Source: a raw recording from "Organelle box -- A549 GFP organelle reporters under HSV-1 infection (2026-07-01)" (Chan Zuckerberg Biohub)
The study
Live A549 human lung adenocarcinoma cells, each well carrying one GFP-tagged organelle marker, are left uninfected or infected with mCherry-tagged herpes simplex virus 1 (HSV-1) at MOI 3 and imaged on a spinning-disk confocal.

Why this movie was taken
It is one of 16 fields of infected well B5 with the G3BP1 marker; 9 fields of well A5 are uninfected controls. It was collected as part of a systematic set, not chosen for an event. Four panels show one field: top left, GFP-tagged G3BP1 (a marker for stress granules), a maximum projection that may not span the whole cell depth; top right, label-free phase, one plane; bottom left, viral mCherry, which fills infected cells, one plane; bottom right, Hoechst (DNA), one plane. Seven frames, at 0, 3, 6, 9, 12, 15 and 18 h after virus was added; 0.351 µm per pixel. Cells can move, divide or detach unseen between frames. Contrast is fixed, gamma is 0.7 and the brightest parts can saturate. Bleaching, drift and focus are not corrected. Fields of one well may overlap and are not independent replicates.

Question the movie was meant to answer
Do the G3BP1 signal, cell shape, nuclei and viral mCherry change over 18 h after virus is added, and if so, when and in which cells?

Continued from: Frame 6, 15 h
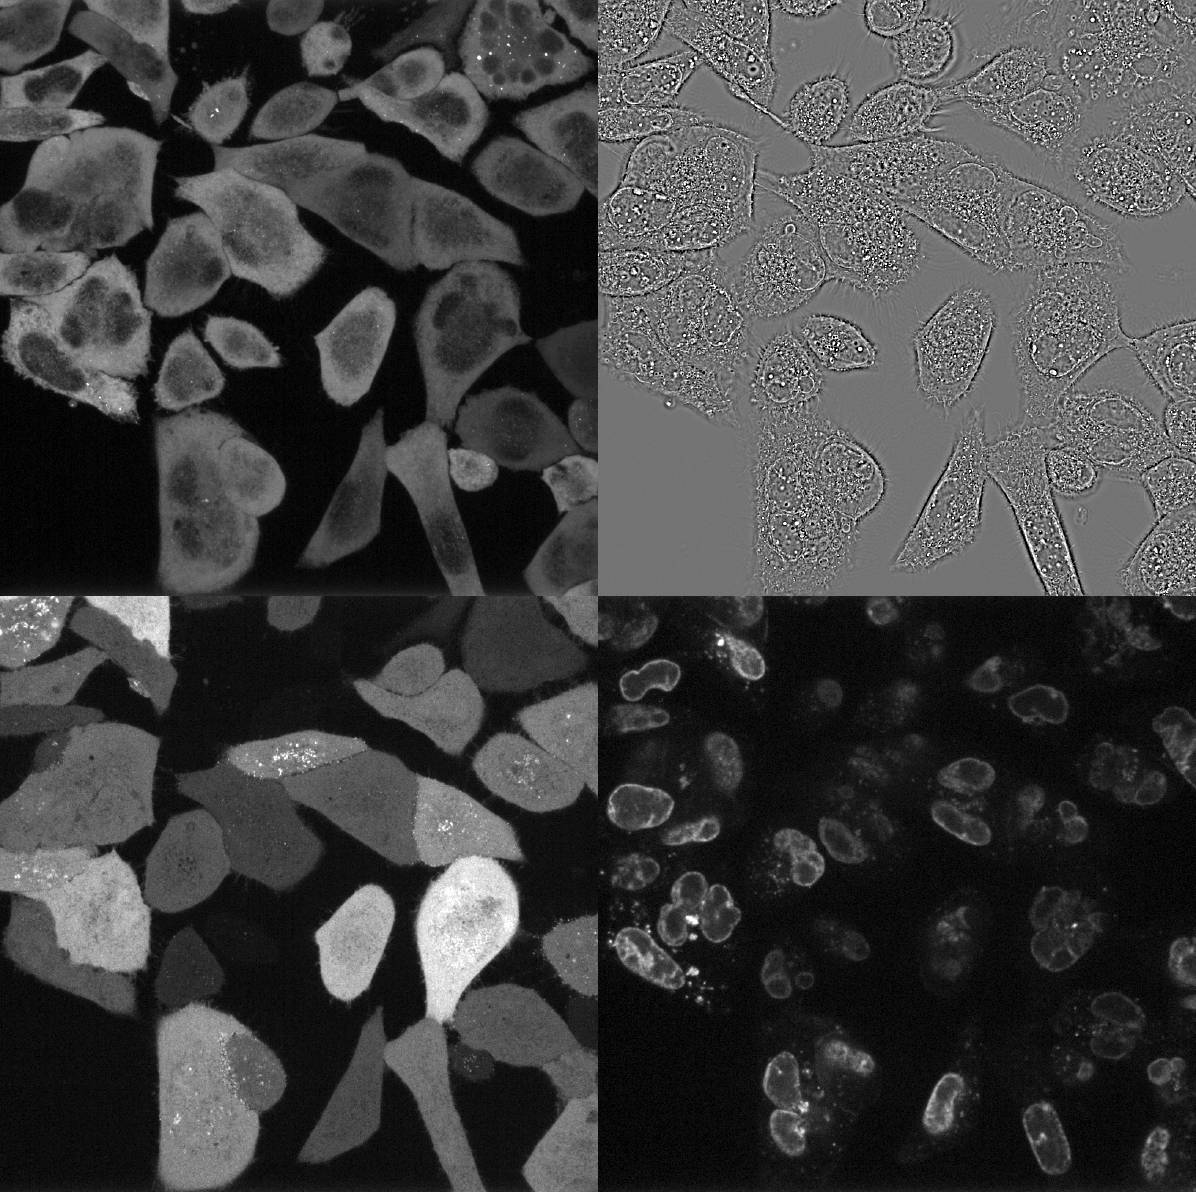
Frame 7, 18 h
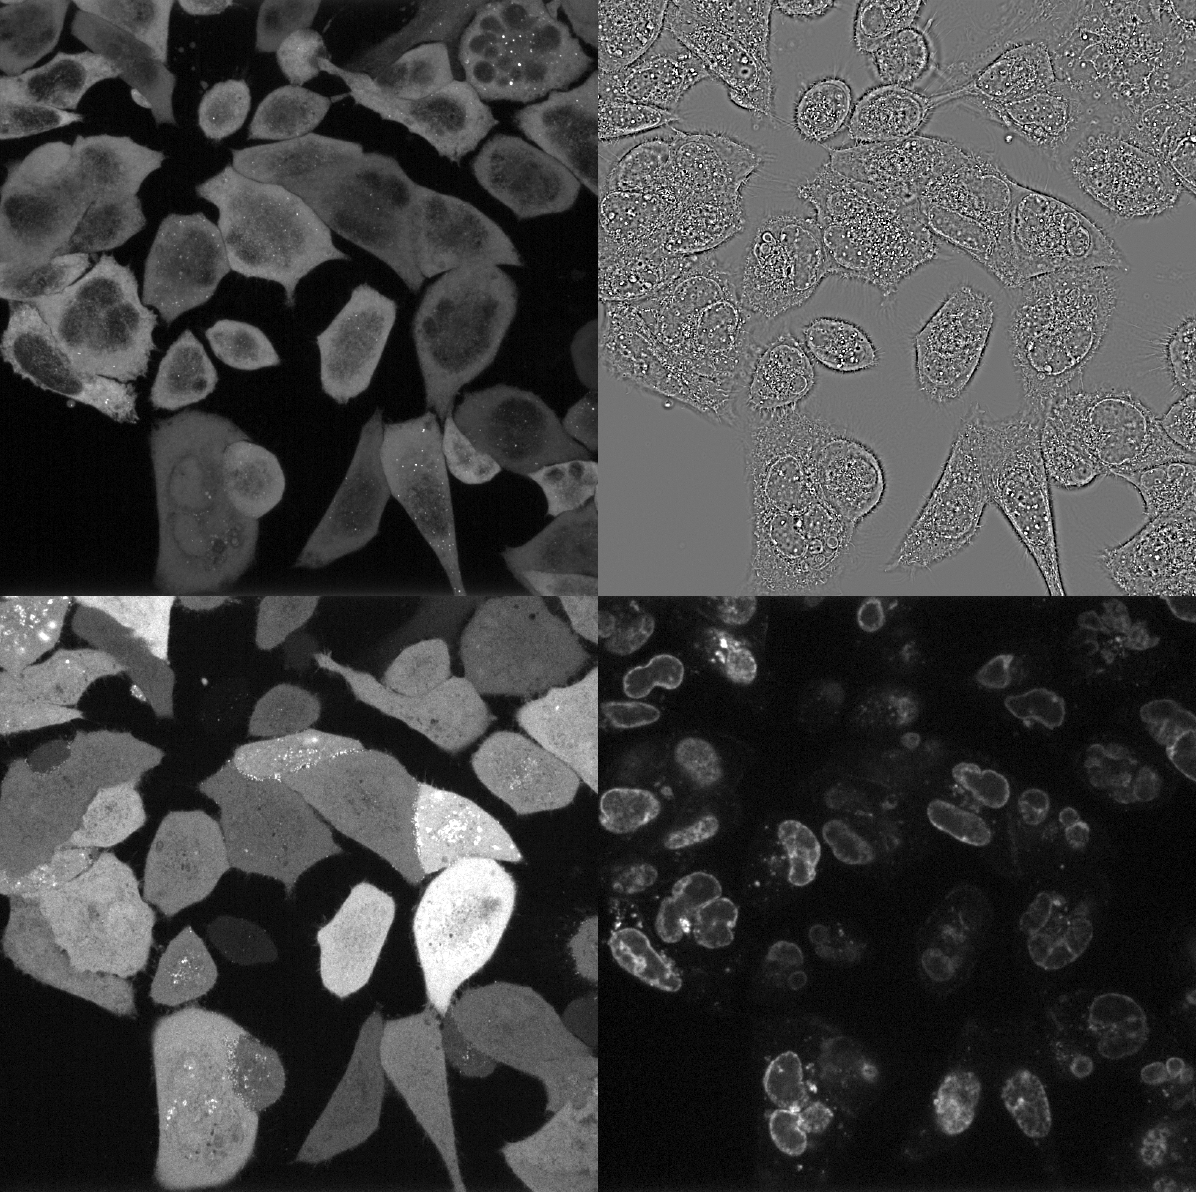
The infection is now in nearly every cell, and most cells remain attached at 18 h. The oval upper cell has turned on mCherry from near background, and the triangular lower-left cell has brightened and gained perinuclear puncta. The cell above the brightest right-hand cell rises sharply, with larger puncta and a beaded contact, compatible with accumulating vesicles or virions at junctions. A compact bright cell stands out with a sharp edge within the upper-left mass, so those neighbours are still separate.

G3BP1 foci do not simply track expression. The contracted upper cell loses its conspicuous foci just as mCherry rises barely above background, which fits antagonists acting at low expression or spontaneous resolution. The multilobed upper-right cell keeps its foci as mCherry rises, and a positive tapered cell at the bottom and two central cells gain fine ones.

In the large bottom cell, G3BP1 redistributes: its cytoplasmic signal falls by roughly a quarter to two fifths while its nuclear signal rises by about 60 to 75%, so nuclei that were dark now equal or exceed the cytoplasm. mCherry persists and the attached neighbour keeps its pattern. Loss of nuclear exclusion, by leakage or altered transport, therefore fits better than reporter loss or focus alone.

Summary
HSV-1 reprograms these A549 cells unevenly: cells change shape first, then express viral genes and reorganise their nuclei. At 0 h the sheet was spread, G3BP1 was mostly diffuse and many nuclei were already lobed. By 3 h some cells had compacted with mCherry still at background; general retraction followed, with cell coverage falling from 82% at 3 h to 59% at 9 h and then holding. At 6 h mCherry was clear in two cells and barely detectable in a few more, while G3BP1 foci, probably stress granules, clustered in other, mCherry-dark cells. Chromatin lay at the nuclear rim and in partitions in several brighter cells by 9 h, consistent with replication compartments. Expression reached most cells by 12 to 15 h and nearly all by 18 h. Early foci mostly faded before or as mCherry appeared, which fits viral antagonism of the PKR–eIF2α pathway or spontaneous recovery. A few neighbours probably fused, most stayed separate and attached, and puncta gathered at some contacts late.

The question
Largely yes. All four features change. Compaction starts by 3 h in some cells and is general by 6 to 9 h. mCherry appears at 6 h and rises asynchronously to 18 h. Nuclear rims are clear at 9 h, with one possible case at 6 h, and then become common. G3BP1 foci peak at 6 to 9 h, mainly in mCherry-dark cells. Exceptions are a right-edge cell positive with foci at 9 h and the multilobed upper-right cell, which keeps foci as mCherry rises. Three uninfected fields showed no general retraction, no mCherry and few clusters of foci; their cells spread to cover more than 90% of the field. Mean G3BP1 fell 43% here, 36 to 39% in two other infected fields and 6 to 14% in uninfected ones, so bleaching alone does not explain it. Only one well of each kind was compared, and viral suppression of granules remains unproven.

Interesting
1. Granules fade before the reporter appears. The compact lower-left pair each had about 13 foci at 6 h; by 12 h they had three and none, with mCherry near background, and turned positive only by 15 h. Antagonists may act below detection, or the stress may pass. The right-edge cell, positive by 9 h, shows that early foci need not mean late expression. Confidence in the order is moderate to high, in the cause low. Track every field at shorter intervals, and compare G3BP1/2-knockout, PKR-knockout and ICP34.5-mutant infections.

2. G3BP1 loses its nuclear exclusion in the large bottom cell. Between 15 and 18 h its nuclear signal rises about 60 to 75% as its cytoplasm dims, while mCherry persists and the adjoining cell keeps its pattern. A leaky nuclear envelope or altered transport could explain it. Confidence in the redistribution is high, in the mechanism low. Image z-stacks with an NLS reporter and lamin.

3. Small syncytia probably form. At the right by 6 h, the left by 9 h and the bottom by 12 h, separate cells come to share an even mCherry fill; at the left and right their nuclei cluster into rosettes by 15 h. This is notable because massive syncytia with wild-type HSV-1 are reported under drug treatment or mutation (PMC5962101). Petal-lobed nuclei existed by 3 h, so a rosette alone, as in the upper-right cell, does not show fusion. Confidence in fusion is moderate. Mix differently labelled cells, image more often, and test gB mutants.

